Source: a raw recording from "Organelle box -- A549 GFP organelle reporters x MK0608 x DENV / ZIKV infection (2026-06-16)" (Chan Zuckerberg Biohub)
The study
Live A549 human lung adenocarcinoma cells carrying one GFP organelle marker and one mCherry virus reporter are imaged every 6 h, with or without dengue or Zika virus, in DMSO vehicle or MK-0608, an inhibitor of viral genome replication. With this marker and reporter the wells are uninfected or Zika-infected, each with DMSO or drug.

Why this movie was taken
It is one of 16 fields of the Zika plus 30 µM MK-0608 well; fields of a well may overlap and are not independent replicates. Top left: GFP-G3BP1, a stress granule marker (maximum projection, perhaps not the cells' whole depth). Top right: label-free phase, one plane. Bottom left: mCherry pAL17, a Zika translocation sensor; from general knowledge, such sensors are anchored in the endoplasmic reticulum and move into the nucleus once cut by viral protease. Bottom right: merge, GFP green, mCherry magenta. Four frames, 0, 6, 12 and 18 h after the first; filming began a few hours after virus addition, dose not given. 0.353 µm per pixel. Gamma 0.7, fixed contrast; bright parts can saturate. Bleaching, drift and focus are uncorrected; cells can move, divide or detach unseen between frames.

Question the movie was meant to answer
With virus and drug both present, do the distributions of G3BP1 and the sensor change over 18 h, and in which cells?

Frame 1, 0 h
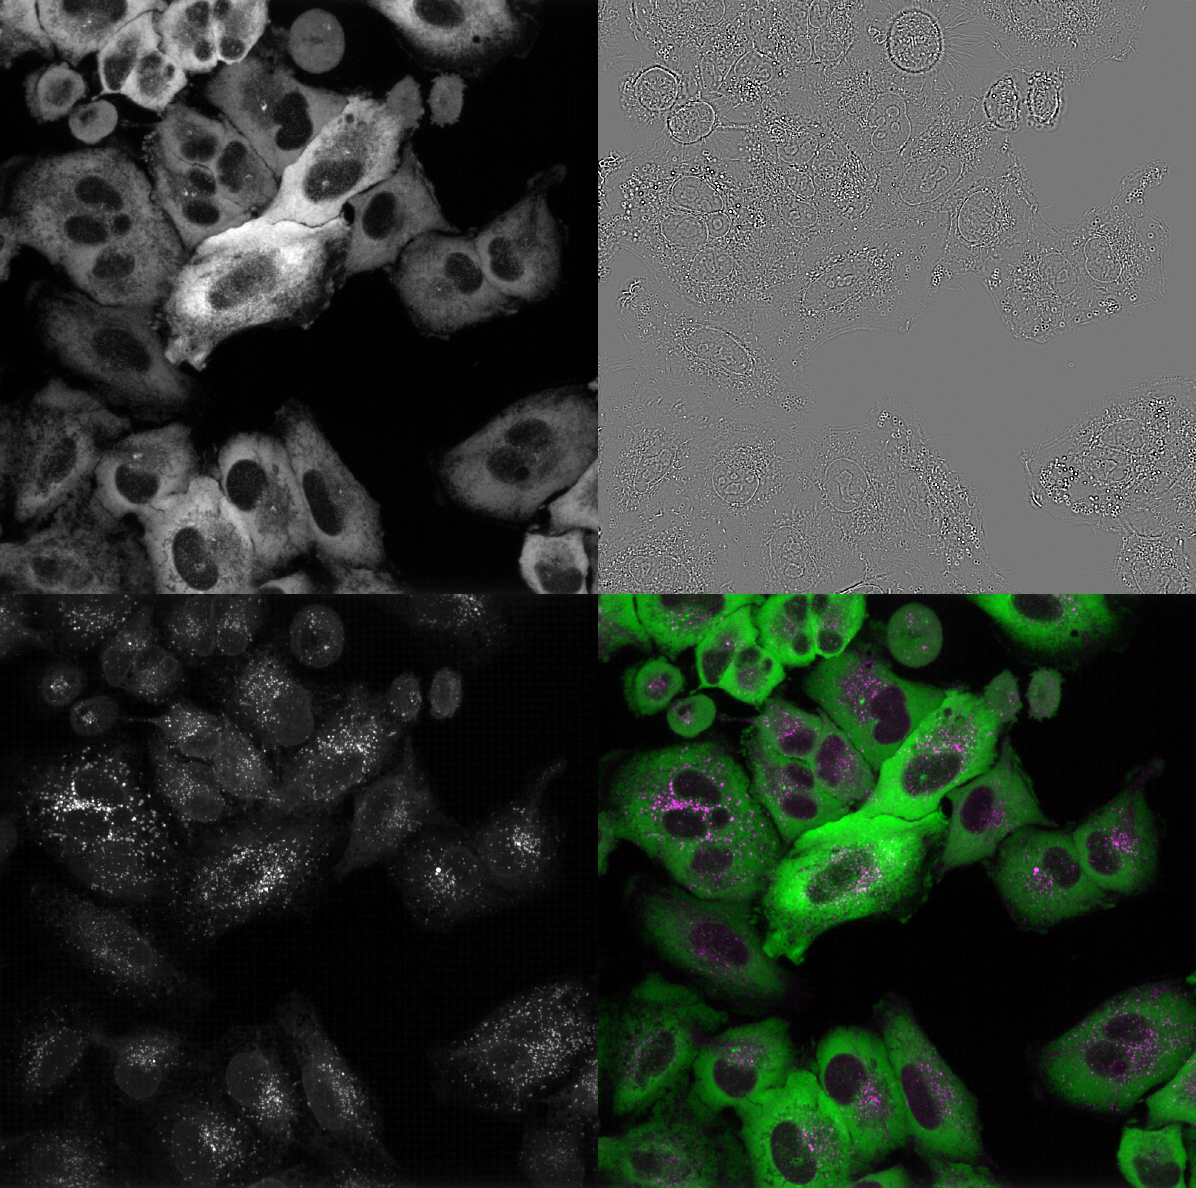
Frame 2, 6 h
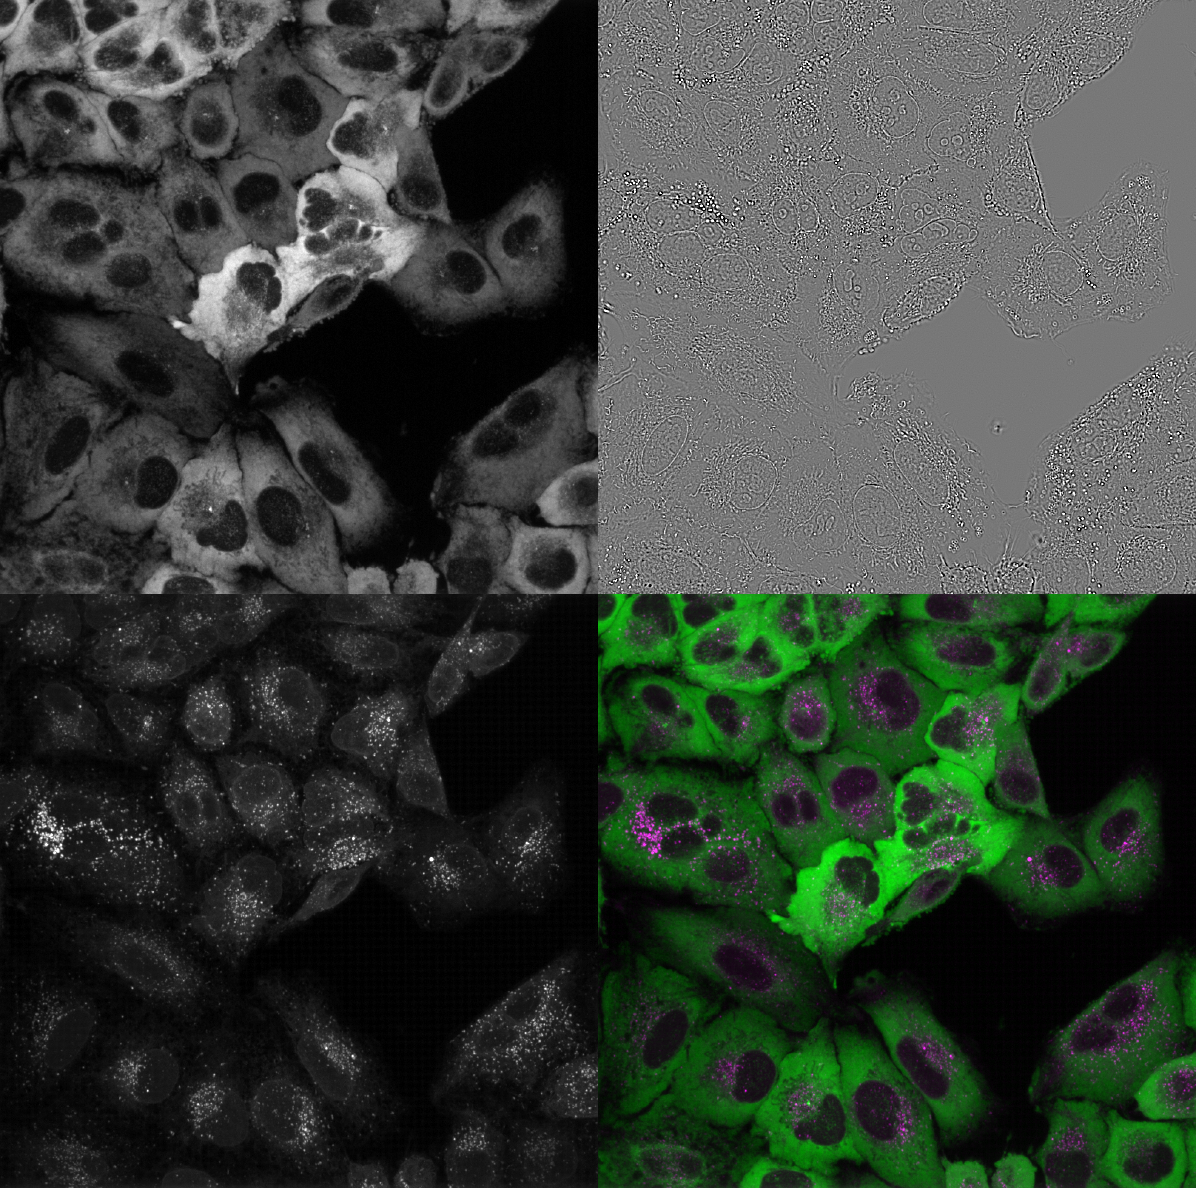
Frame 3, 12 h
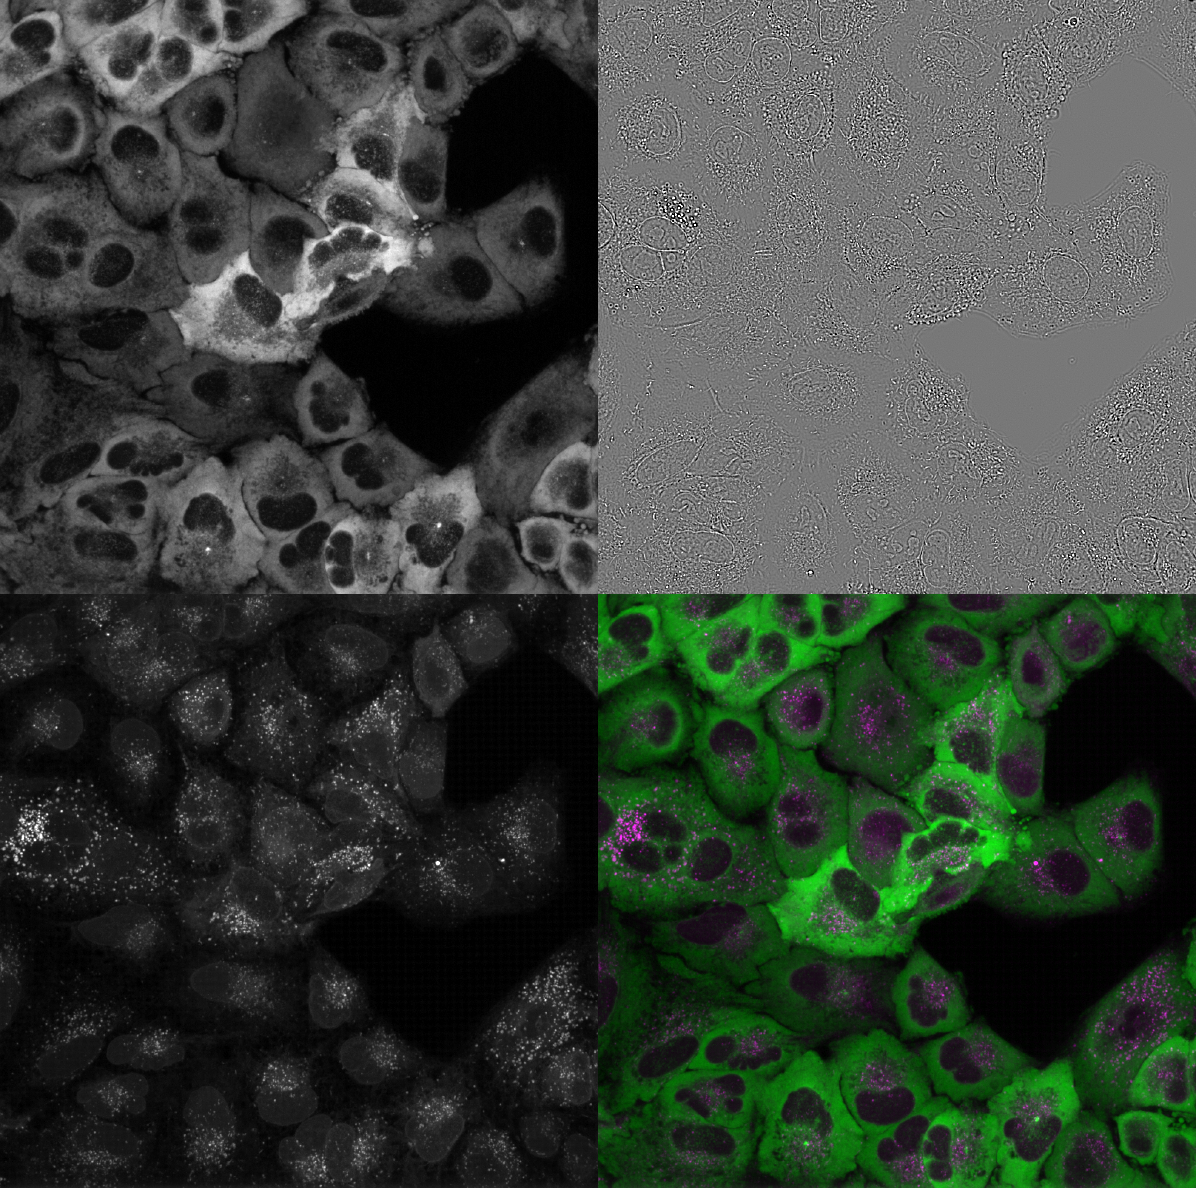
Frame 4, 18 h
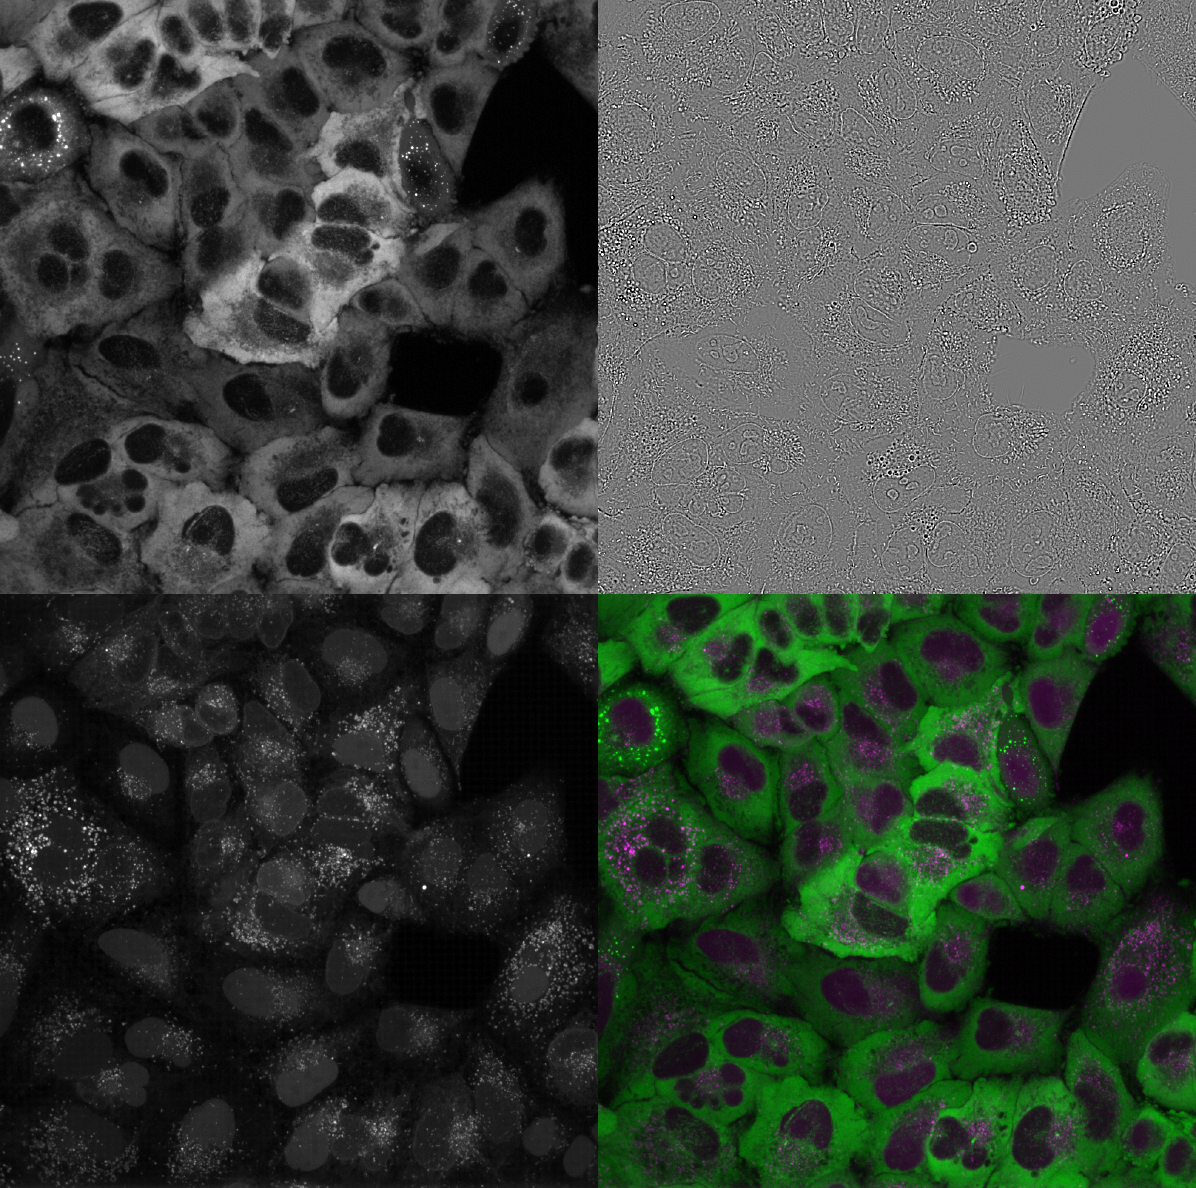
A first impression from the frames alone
Most cells with a sensor-filled nucleus keep G3BP1 dissolved. At 18 h only about four cells hold many granules, yet far more have filled nuclei. Sensor release therefore seems either to precede granule assembly or to occur without it. Inference: with genome copying restrained, a cell might make enough protease to cut the sensor but too little double-stranded RNA to trigger PKR and condense G3BP1. In that case the drug would separate the two readouts, not merely delay both. Flavivirus suppression of granules is an alternative.

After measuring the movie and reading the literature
Most Zika-marked cells lack stress granules under drug
In three fields of one well with Zika virus and a replication inhibitor, 75 of 87 cells whose virus sensor had moved into the nucleus showed no stress granules at 18 h, but 31 of 67 such cells without drug also showed none, so whether the drug separates the two events or only slows them is not settled.

What could not be tested comes first. The cause is untested: no double-stranded RNA, PKR or phospho-eIF2α was measured. Delay and decoupling differ only in granule probability at a known time since sensor release, and frames 6 h apart do not give that. Each condition is one well.

The observation holds. In the main field at 18 h, 15 of 18 filled nuclei belong to cells without granules; three are granular, and a fourth granular cell is cut by the edge. Across three fields of the well 75 of 87 filled cells lack granules. One uninfected, drug-treated field had three filled calls at 12 h and at 18 h, none granular, though seven false calls at 6 h, two counted granular, show the noise of the method.

The state is not made by the drug. In two vehicle fields with Zika, granules are present in 0/17, 22/65 and 36/67 filled cells at 6, 12 and 18 h, so 31 of 67 lack them at the end. Many cells therefore release the sensor without visible granules. That release always comes first is not shown: 12/59 and 11/37 vehicle cells not called filled counted as granular at 12 and 18 h, and 4/102 with drug at 18 h. Neighbours' granules inflate these counts by an unknown amount.

Filling with drug lags vehicle by about 6 h. At comparable filling, shuffled crops scored by eye gave 12/87 granular with drug and 22/65 without, odds ratio about 3. Against decoupling, two of five nuclear-level bins show no deficit (4/22 vs 3/17; 3/7 vs 1/7), much of the gap lies in the dimmest bin (0/28 vs 5/13), and a stricter spot cut-off narrows it (9/87 vs 13/65). A few hours' difference in time since filling could explain the rest. Granular drug cells had brighter nuclei by eye score but not significantly by automatic count, and vehicle cells showed no such link. Three granular cells in the main field lie where nuclei already looked filled at 12 h, a tentative match.

Projection and excerpting matter. A maximum projection may miss granules outside its depth or overlay neighbouring cells, size reduction can hide small granules, and oscillating granules can fall between frames. These could lower counts in both arms but do not obviously create the difference.

The nearest paper opened, PMC10653888, reports late PKR-dependent eIF2α phosphorylation in Zika-infected A549 cells, so a late granule response is expected. What is left as new is the live count with and without MK-0608. I judge a slowed sequence likeliest, at about 60%, and drug decoupling possible, at about 20%.

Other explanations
1. The drug separates the readouts, with enough protease but too little double-stranded RNA: about 20%. For: 12/87 vs 22/65, odds ratio about 3 adjusted for level. Against: no deficit in 2 of 5 level bins (4/22 vs 3/17; 3/7 vs 1/7), the gap rests largely on the dimmest bin (0/28 vs 5/13), one well per arm, steep DMSO granule curve, 12 drug cells do form granules. Mechanism untested.
2. Zika suppression of granules: about 12% as main reason. For: 31/67 filled DMSO cells lack granules at 18 h; about 10% of Zika-infected Huh7 cells hold TIA-1 granules. Against: it does not by itself give fewer granules where filling lags; no arsenite challenge was done.
3. Artefact: about 8% as the whole story. For: false filled calls in uninfected cells (7/37 at 6 h), neighbours' granules in automatic counts, granules that oscillate between 6 h frames, spots outside the projected depth or lost on size reduction. Against: granules are plain in the same frames, in drug and DMSO alike, and eye scores repeat the result.

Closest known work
Nearest: PMC10653888 (opened, passages). Same: Zika in A549, PKR-dependent eIF2α phosphorylation late (after 12 h, peak 24 h); infection and stress markers coincide only partly; for dengue 4, focus-edge cells hold much double-stranded RNA without phospho-eIF2α. It calls for live imaging of the sequence. Differs: fixed cells and cytometry; no protease sensor or polymerase inhibitor in the passages read. Left as new: the live count of sensor release against G3BP1 granules, with and without MK-0608.
PMC6613768 (opened, passages): Zika in Huh7, about 10% of infected cells with TIA-1 granules, 1-25% across markers; fixed, no drug.
PMC5531678 (opened, passages): Zika does not induce granules in Vero and blocks arsenite granules.
PMC5225315 (opened, passages): dengue in Huh7, no granules detected, few sporadically oscillating ones in earlier work.
PMC9640912 (opened, passages): ER-anchored protease reporter enters nuclei from about 8 h after dengue infection; no G3BP1.
PMC4862633 (opened, passages): 7-deaza-2'-C-methyladenosine (MK-0608, established knowledge) inhibits Zika replication in Vero; no granules in passages read.
PMC13497286 (opened, passages): live G3BP1-GFP granule timing for a coronavirus and an alphavirus.

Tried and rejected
First segmentation counted gaps between cells as nuclei and missed a granular cell; replaced. A batch run gave no output; rerun. Wide territories picked up neighbours' granules; narrowed.
Other cut-offs, drug 18 h vs DMSO 12 h, granular/filled: at least 8 spots 14/87 vs 29/65; at least 13 spots 9/87 vs 13/65 (a smaller gap); ratio >2.5 9/71 vs 21/57; nuclear >75 10/59 vs 17/52. Level-stratified automatic odds ratio 2.9. Nuclear level alone rejected as filled criterion because uninfected cells reach 73 at the 90th percentile. Tracking across 6 h frames not attempted beyond by-eye position matching of 3 cells.

